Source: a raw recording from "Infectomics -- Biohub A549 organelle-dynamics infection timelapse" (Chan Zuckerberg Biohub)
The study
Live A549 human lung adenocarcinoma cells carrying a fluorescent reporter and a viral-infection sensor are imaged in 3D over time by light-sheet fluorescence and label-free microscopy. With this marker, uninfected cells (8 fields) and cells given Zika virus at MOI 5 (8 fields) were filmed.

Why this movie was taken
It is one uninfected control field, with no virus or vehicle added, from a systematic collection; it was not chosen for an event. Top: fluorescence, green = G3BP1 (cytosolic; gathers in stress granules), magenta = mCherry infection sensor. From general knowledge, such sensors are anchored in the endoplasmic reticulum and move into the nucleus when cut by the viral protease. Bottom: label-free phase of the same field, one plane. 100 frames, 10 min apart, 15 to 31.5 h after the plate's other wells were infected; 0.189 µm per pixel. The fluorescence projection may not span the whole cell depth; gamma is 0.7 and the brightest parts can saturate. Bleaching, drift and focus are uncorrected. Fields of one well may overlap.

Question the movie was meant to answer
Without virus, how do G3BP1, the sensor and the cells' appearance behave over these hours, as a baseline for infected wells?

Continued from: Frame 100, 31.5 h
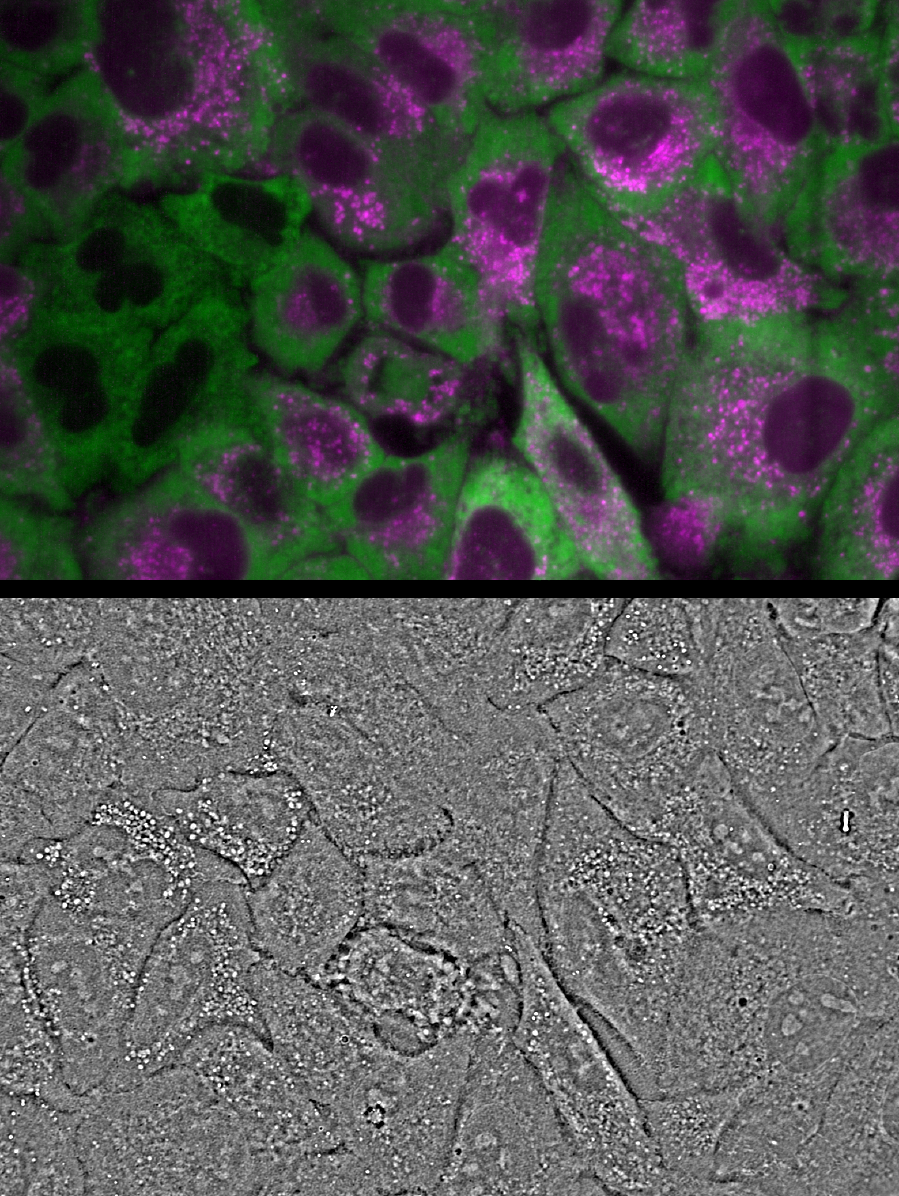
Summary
This A549 sheet sustains itself by repeated division while keeping translation-stress and protease readouts quiet. At least a dozen cells complete mitosis between 15.0 and 31.5 h, and another is dividing at the end. Each cycle follows one pattern: the nuclear G3BP1 exclusion collapses, consistent with envelope breakdown; the cell retracts into a sphere; about 20 to 40 minutes later it splits, often blebbing. Daughters usually flatten and rebuild G3BP1-excluding nuclei within about an hour, so adhesion and nuclear import recover quickly. Two-nucleus cells lose both boundaries together, as expected with shared CDK1 activity. One apparently makes three daughters (18.5 h), the other two (19.3 to 19.7 h). Both sensor-poor cells also divide (20.8 and 24.5 h), so division does not need high sensor expression. Between divisions, cells reposition nuclei and puncta; one bright daughter slides away from its sister (18.8 h), which later becomes spindle-shaped and moves too (25.5 to 28.8 h). No cell death is confirmed; rounded cells that could be followed went on to divide.

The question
The movie answers it largely for this field, but only partly as a general baseline. G3BP1 stays diffuse, cytoplasmic and without clear stress granules from 15.2 to 31.5 h, even through rounding (17.8, 22.0 and 24.2 h); the blurred 15.0 h frame cannot test this. Its overall signal falls by about a third, so dimming alone does not mean infection. The sensor remains mainly in perinuclear puncta; its faint nuclear signal does not rise and ends about a quarter lower. During mitosis that signal leaves the chromosome region (19.2 h) and returns over new nuclei (19.5 h). Phase shows an almost continuous sheet with temporary mitotic gaps. Infected cells should therefore be judged on sustained interphase change. One infected field of the same experiment shows such change: nuclear sensor at least twice this level and many more bright G3BP1 foci, so the reporters can respond. Small granules, focus-dependent intensity, most other fields and these particular cells' capacity to form granules remain untested.

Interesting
Irregular nuclei recur after division. Lobed or paired nuclei appear in sensor-poor daughters at 21.2 and 24.8 h and persist in some at 31.5 h, while another nucleus becomes oval. Incomplete chromosome gathering before envelope reassembly is likely. I am confident of the shapes, less so of the cause; labelled chromatin and lamin in 3D, with unlabelled parental cells and lower light exposure, would test it.

Two-nucleus cells have different division outcomes. In other work, extra centrosomes may cluster into a bipolar spindle or form three poles [PMC10413984]. Synchronous entry is convincing; the third daughter is less certain because its mother met the field edge. Centrosome and histone labels with a wider field would decide.

Sensor puncta behave like partitioned organelles, with one-sided inheritance (19.7 h) and mirror placement (31.5 h). They may be endolysosomes carrying mCherry, which keeps fluorescing in lysosomes [PMC3931630]. Confidence is moderate; LAMP1 and ER co-labelling, plus an uncleavable sensor to test the faint nuclear pool, would help.

